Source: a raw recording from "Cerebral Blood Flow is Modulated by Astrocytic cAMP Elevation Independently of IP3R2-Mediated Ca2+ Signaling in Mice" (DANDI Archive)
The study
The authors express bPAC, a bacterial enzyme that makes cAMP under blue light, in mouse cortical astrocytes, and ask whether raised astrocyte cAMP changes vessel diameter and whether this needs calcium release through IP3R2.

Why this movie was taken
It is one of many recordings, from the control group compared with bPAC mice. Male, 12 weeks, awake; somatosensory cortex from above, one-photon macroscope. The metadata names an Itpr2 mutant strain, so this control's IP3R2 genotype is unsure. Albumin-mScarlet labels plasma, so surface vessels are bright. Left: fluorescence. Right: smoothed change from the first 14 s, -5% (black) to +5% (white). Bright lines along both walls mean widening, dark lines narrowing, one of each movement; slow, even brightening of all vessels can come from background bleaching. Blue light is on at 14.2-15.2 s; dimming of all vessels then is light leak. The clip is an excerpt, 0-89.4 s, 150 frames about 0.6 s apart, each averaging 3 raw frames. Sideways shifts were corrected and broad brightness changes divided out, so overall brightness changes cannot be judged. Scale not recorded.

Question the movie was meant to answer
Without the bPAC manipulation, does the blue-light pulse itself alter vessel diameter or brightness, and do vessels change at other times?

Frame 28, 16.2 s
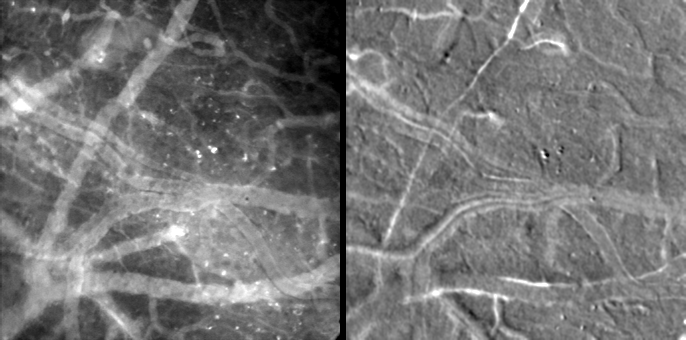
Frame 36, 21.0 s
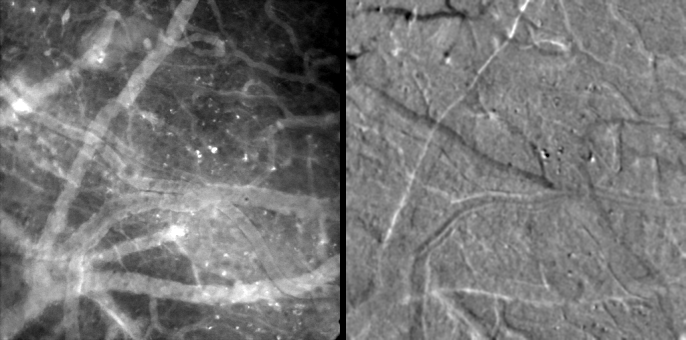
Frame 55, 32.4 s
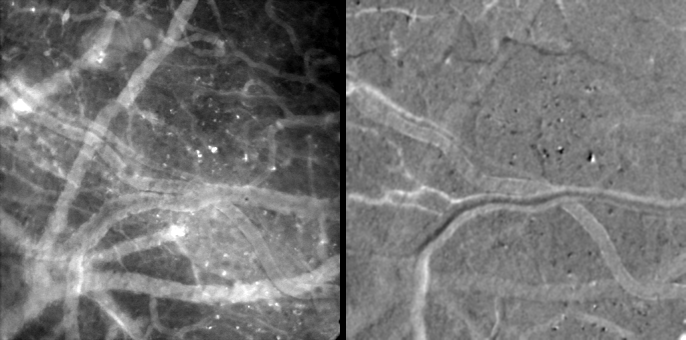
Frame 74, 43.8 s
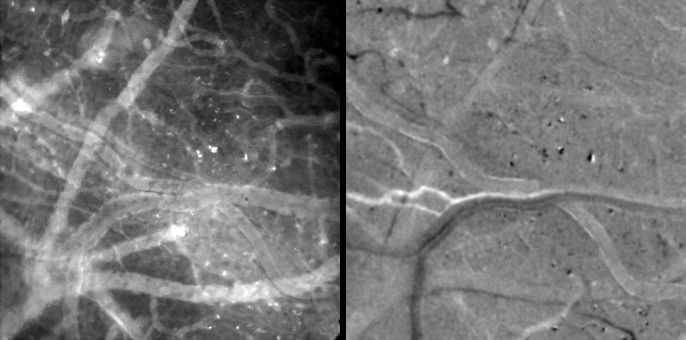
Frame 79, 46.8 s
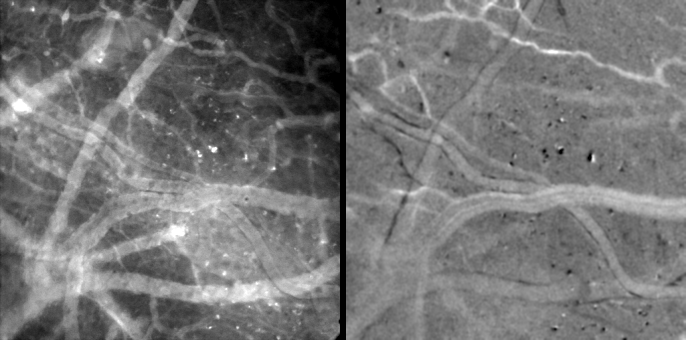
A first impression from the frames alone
During widening, the artery wall facing away from the neighbouring vein seems to move most, while narrowing is more symmetric. Seen: at 37.8, 58.2, 68.4, 81.6 and 86.4 s (partly at 7.2 s) the stronger bright line lies on the wall away from the diagonal vein upstream, then switches at the bend to the wall away from the trunk vein. The curved segment near the junction is brightest on the side away from the forked vein's stem. Strong narrowing (25.2, 40.8 s) gives nearly equal dark lines on both walls. A single rigid shift would not keep choosing the vein-free side around bends. Inference: contact with a vein may restrain one wall, an uneven perivascular space may give one wall more room, or the artery may bow slightly as pressure rises. Vein glare masking the near wall is the main alternative. If real, it would bear on how pial arteries displace surrounding fluid.

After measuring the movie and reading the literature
Artery walls brighten unequally; vein restraint not shown
As a surface artery in an awake mouse widens and narrows about every five seconds, the wall facing away from a vein usually brightens more (13 of 17 stretches with a clear vein side), but tests of how far each wall really moves do not show that veins hold the near wall back.

First, what is missing: plasma label in a one-photon projection shows neither the wall, nor the perivascular space, nor depth. The cause of any one-sided movement is therefore untested here, and the decisive stretch beside the trunk vein could not be measured.

The slender vessel is a rhythmically active, probable artery that cycles about every 5.3 s, within the 0.1-0.3 Hz band known for mouse pial arteries. Its paired wall lines are not tissue shift.

The first reader's brightness pattern is partly there. Where vein signal clearly lies on one side, the far wall brightens more in 13 of 17 short bins of this one artery. But unevenness is just as large where no side has clear vein signal, and along part of the upstream stretch the brighter side alternates.

Brightness is displacement multiplied by edge contrast. I separated them by asking how far the wall signal's peak travels, which simulations show follows movement. Three of eight usable sections have unequal travel: A2, B and D2. At A2 the vein-side wall moves further, opposite to the claim, and its dimmer line reflects lower contrast. At B the free wall moves further, as claimed. At D2 the lower wall moves more, with little vein signal on either side, and one of six settings gives almost no difference. A1, C1, C2, D3 and D4 are undecided; D1 is unusable. Of the sections with a clear vein on one side and a clear result, one is for and one against: a vein rule is not supported, nor fully excluded.

Symmetric narrowing is partly a display effect. The panels compare with the first 14 s, while the horizontal artery drifts sideways; simulated equal cycling plus drift produces a false difference. Removing drift leaves a difference in two of nine sections, D1 and D2. Against a drift-only reading, the other two measured movies lean the same way, with the interval excluding zero in 3 of 12 sections. This may be real or optical.

Uneven wall brightening occurs in both other measured movies, without a parallel vein; unequal displacement did not clearly repeat there. Depth summing, smoothing and the fixed baseline could all produce part of the pattern; three-frame averaging is unlikely to.

The nearest known result is that pial arteries sit off-centre in their perivascular spaces. That could give unequal movement, but was measured in static shapes. I commit to contrast, overlying vein light and drift for most of the pattern, a small unequal movement at the bend and below the junction of unknown cause, and about 10% for vein restraint. The record does not mention it; the paper was not found.

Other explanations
Vein contact restrains the near wall (about 12%): for, 13 of 17 bins in brightness and section B in displacement; against, section A2 in displacement (opposite, interval excludes 0), A1 no difference, unevenness as large without a clear vein side and in other movies without a parallel vein. C2 has veins on both sides and does not test it.

Vein glare or a static overlying line masks the near wall (about 60% as main cause at C1/D1): steep static gradient (about 21) lies on the wall that appears still, and the fit explains only 22-33% there. Does not explain D2.

Whole-tissue shift (under 5%): at most 0.03 px per SD. Slow local sideways drift of the artery is real and affects snapshots.

Uneven perivascular space or tethering (about 40% for the remainder at B/D2): agrees with known off-centre spaces; untested.

Out-of-plane tilt or depth change (about 25% for the remainder): cannot be excluded in one-photon images.

Outward bowing at bends (about 10%): the sign at D2-D4 does not flip with curvature, though D3 and D4 intervals include 0.

Processing: the projection sums depth, so it can mix vein and artery light; the right panel's smoothing, division of broad brightness and first-14 s baseline can create false unevenness. Averaging 3 raw frames (0.6 s) is short against 5.3 s and is unlikely to. Displacement tests used the left panel, which is still resized and brightness-divided; the raw frames and the rest of the recording were not available.

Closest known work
Nearest: PMC10351203 (opened): murine pial arteries are typically off-centre in the perivascular space, short side about half the long side. Same: unequal room on two sides. Differs: static shapes, no wall motion, no vein rule. What would be left as new is cycle-locked unequal wall movement, which here is weak (3 of 8 sections) and without cause.
PMC7441569 (opened): tissue displacement 20-80% of arteriolar wall motion, variation attributed to width and depth of the space; not opposite walls.
PMC7771676 (opened): models wall expansion plus rigid artery motion; simulation at heartbeat frequency.
PMC11291892 (opened): periarterial spaces exceed perivenous ones; no motion asymmetry in passages read.
PMC9941497 (opened): 0.1-0.3 Hz pial artery oscillations in mice; diameter only.
PMC6242982 (opened): wall motion drives perivascular flow; wall speed from diameter in passages read.

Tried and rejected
Gradient-normalised displacement: unreliable where static lines overlie the wall. Moving-edge fit: failed fits discarded; small true displacements recovered poorly (0.2 fitted as 0.08-0.58). Whole-tissue shift: rejected with a positive control. Frames 23-37 excluded (light pulse and following shift). Segment o5_S3: signal too weak. My first statement that the pattern does not follow veins was withdrawn after the bin count. The straight claim that drift explains all of the widening-narrowing difference was also withdrawn. Vein side was judged from background fluctuation, not measured distance. The vessel's identity as an artery was not independently verified.

